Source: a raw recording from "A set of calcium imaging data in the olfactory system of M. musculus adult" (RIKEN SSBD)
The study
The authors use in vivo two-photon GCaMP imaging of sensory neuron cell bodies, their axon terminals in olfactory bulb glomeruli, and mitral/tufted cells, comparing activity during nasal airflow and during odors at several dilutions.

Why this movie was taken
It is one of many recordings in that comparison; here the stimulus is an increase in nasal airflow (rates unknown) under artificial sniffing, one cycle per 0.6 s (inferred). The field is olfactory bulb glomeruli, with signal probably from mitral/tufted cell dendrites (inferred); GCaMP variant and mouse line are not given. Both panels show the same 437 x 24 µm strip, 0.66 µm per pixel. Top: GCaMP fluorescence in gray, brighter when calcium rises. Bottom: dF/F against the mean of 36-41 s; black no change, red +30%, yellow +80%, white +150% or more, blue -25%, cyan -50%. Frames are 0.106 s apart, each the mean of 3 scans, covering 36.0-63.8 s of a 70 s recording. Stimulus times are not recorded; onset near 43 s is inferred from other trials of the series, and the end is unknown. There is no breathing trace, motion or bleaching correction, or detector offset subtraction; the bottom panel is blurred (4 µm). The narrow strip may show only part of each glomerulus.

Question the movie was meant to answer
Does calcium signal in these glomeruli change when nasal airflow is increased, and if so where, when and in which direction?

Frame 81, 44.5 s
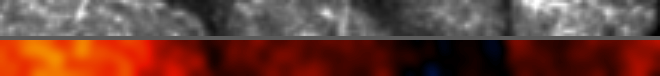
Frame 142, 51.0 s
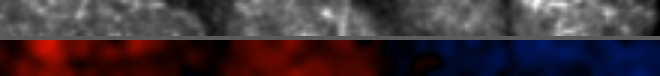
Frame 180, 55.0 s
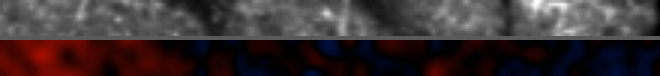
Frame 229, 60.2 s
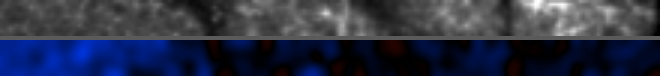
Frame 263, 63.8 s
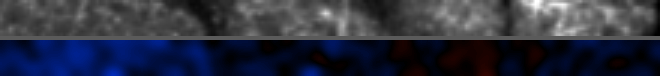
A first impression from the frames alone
Excitation flips within about a second into a long deficit that acts like withdrawal of a tonic calcium floor. Seen: the outer half crests about 9% above baseline at 55.5 s, crosses baseline near 55.8 s, is about 13% below by 56.5 s, and stays low for about 8 s with no recovery. The deficit fills the territory and stops at its border. It is much less graded than the excitation: at the peak the outer half was about 63% up and the inner part about 40%, and at 55 s about 8% and 2-3%, yet both parts end about 8-17% low. My notes give a similar depth after a much larger amyl acetate response in the same field. Inference: the loss does not scale with prior drive, as if ongoing receptor input or tonic tuft depolarisation were switched off, perhaps by adapted receptor neurons or lasting presynaptic GABA-B inhibition. Blood absorption or focus change could mimic it.

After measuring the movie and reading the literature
Similar after-stimulus calcium dip following air or odor
In one smell-processing unit of one mouse, in both recordings available, calcium signal fell after stimulation to about 12% below its starting level for at least 8 seconds, by nearly the same amount after extra airflow as after an odor response more than four times larger; why it falls was not tested.

What is missing comes first: no blank trial, no calcium-insensitive channel, no flow trace, no drug, one other movie. And in the airflow movie itself the key prediction of tonic withdrawal, loss of sniff ripple beyond mere dimming, was not met with confidence (ratio 0.59-1.09).

The dip itself is real. Near 55.5 s the first territory drops from a small residual excitation through baseline, with a time constant of about half a second, to -13% outside and -10% inside, and stays there for the 8 s left in the file. All 18 sub-tiles fall below their lowest baseline block. It is not confined to this glomerulus: the fourth falls by 5% in air, the third by a similar amount after odor, and gap and edge pixels dim in air. Nor is it ungraded: more excited pixels dim more (r = -0.74).

The useful result is the comparison with amyl acetate. In 2 of 2 trials, the same glomerulus ended at nearly the same depth, -12.0 and -12.1%, although odor drove it 4-5 times harder by integral. The gray panel and four baseline windows agree within about 2 points, as do 15 of 18 tiles. Agreement to 0.1 point is partly chance, since other territories differ between trials by 3-6 points. Two trials in one glomerulus cannot establish that depth is independent of drive.

After odor the sniff ripple falls to 0.23-0.49 of what dimming predicts, with the fourth territory unchanged. That supports a real loss of sniff-driven activity there. But ripple left at the common floor is unequal (2.2 after air, 0.9 after odor), and the territory with the most ripple has a small deficit. A simple switch-off of sniff input therefore does not fit.

Bleaching should follow response size; focus drift should not repeat the same map beside stable texture; both are unlikely. Blood absorption and an airflow undershoot remain possible in the air trial. Baseline division, frame averaging, blur and color clipping do not explain the step, but absolute depth and recovery after 63.8 s are unknown.

The nearest paper I opened, PMC4585128, shows weaker glomerular odor responses after a long odor, attributed to peripheral adaptation. What is left as new is a sub-baseline level of similar depth after airflow and odor. The likely source, Iwata et al. 2017, could not be read. Verdict: a real dip, probably neural, an ordinary kind of after-effect with one interesting, thinly sampled equality. Receptor, GABA-B and tonic-dendrite mechanisms are all untested.

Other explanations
1. Blood-volume absorption, 14%. For: local, seconds long, unmasked at offset; gap and edge pixels also dim in air; air ripple is compatible. Against: equal depth after a 4-5x response, no recovery in 8 s, and odor ripple loss far beyond dimming.
2. Airflow or carrier lower after the step than before, 10% (air trial). For: g4 dips too. Against: odor trial reaches the same g1 floor; g4 ripple barely changes. Flow not recorded.
3. Focus change or drift, 5%. For: apparent g1 shift up to 0.5 display px (0.3 µm); edge dimming in air. Against: same map in 2 of 2 trials (r = 0.81), neighbor texture contrast 0.95-0.98 of baseline versus 0.64-0.77 in g1.
4. Bleaching of calcium-bound GCaMP, 3%. For: no recovery. Against: depth does not follow the integral; baselines differ by a similar factor in all territories between trials (0.91-0.94), though trial order is unknown.
5. Slow rundown, 3%. Pre-stimulus outer slope -0.27 ± 0.26 %/s (air), -0.04 ± 0.19 (odor): could add a few percent in air but not a one-second step.
Lateral inhibition from glomeruli outside the strip is a form of suppression and is not excluded.

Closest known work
NEAREST: PMC4585128 (opened, passages). Mouse GCaMP2 glomerular imaging: a 30 s odor reduces later odor responses for minutes while olfactory nerve stimulation responses are unchanged, pointing to peripheral adaptation. Same: reduced activity in the same structure after a sustained stimulus. Differs: tests later odor pulses, not fluorescence below baseline; no airflow step. Left as new: a sub-baseline level of similar depth after airflow and after odor, in one glomerulus.
PMC6597857 (opened, passages): artificial inhalation, two-photon GCaMP6f; suppression locked to inhalation, clean air included, whose detection depends on baseline activity. Differs: phasic, not seconds after offset.
PMC11908152 (opened, passages): suppressed mitral/tufted glomeruli, suppression growing with excitation; no match for offset terms.
PMC3578271 (opened, passages): OFF and inhibited juxtaglomerular cells, isoamyl acetate. Differs: OFF is a calcium increase in other cells.
PMC3610170 (opened, passages): sniff bursts can produce apparent offset responses, awake mice.
PMC8275716, PMC4219419 (opened, no match for the search words).
PMC7335155 (opened, passages): cites presynaptic GABA-B inhibition and the likely source.
PMC4463813 (not opened, abstract opening only): mitral cell afterhyperpolarization.

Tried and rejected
First color decoding took red = 255 as 30%; corrected to about 231. One registration run failed on a version mismatch and was rerun. Rejected: deficit exclusive to g1 (g4 in air, g3 after odor, gaps and edge also fall). Weakened: ungraded deficit (r = -0.74). Not supported: ripple loss beyond dimming in the air trial (0.59-1.09). Half-amplitude borders agree only within about 20 px (182/203 air, 199/180 odor). Gap and edge pixels are too dim and blurred for a clean absorption test; their dimming in air is counted against my reading.

Could processing have produced it? The pre-stimulus baseline is a fixed 36-41 s mean, so division cannot create a step at 55.6 s; moving the window changes depth by about 1-2 points. The 3-scan averaging and 4 µm blur soften edges and times but cannot make an 8 s step. Blue clipping is absent (at most 0.002% of pixels). The excerpt stops at 63.8 s, so 'no recovery' covers 8 s only. Detector offset and display scaling make absolute depth uncertain. The narrow strip may show only part of each glomerulus.

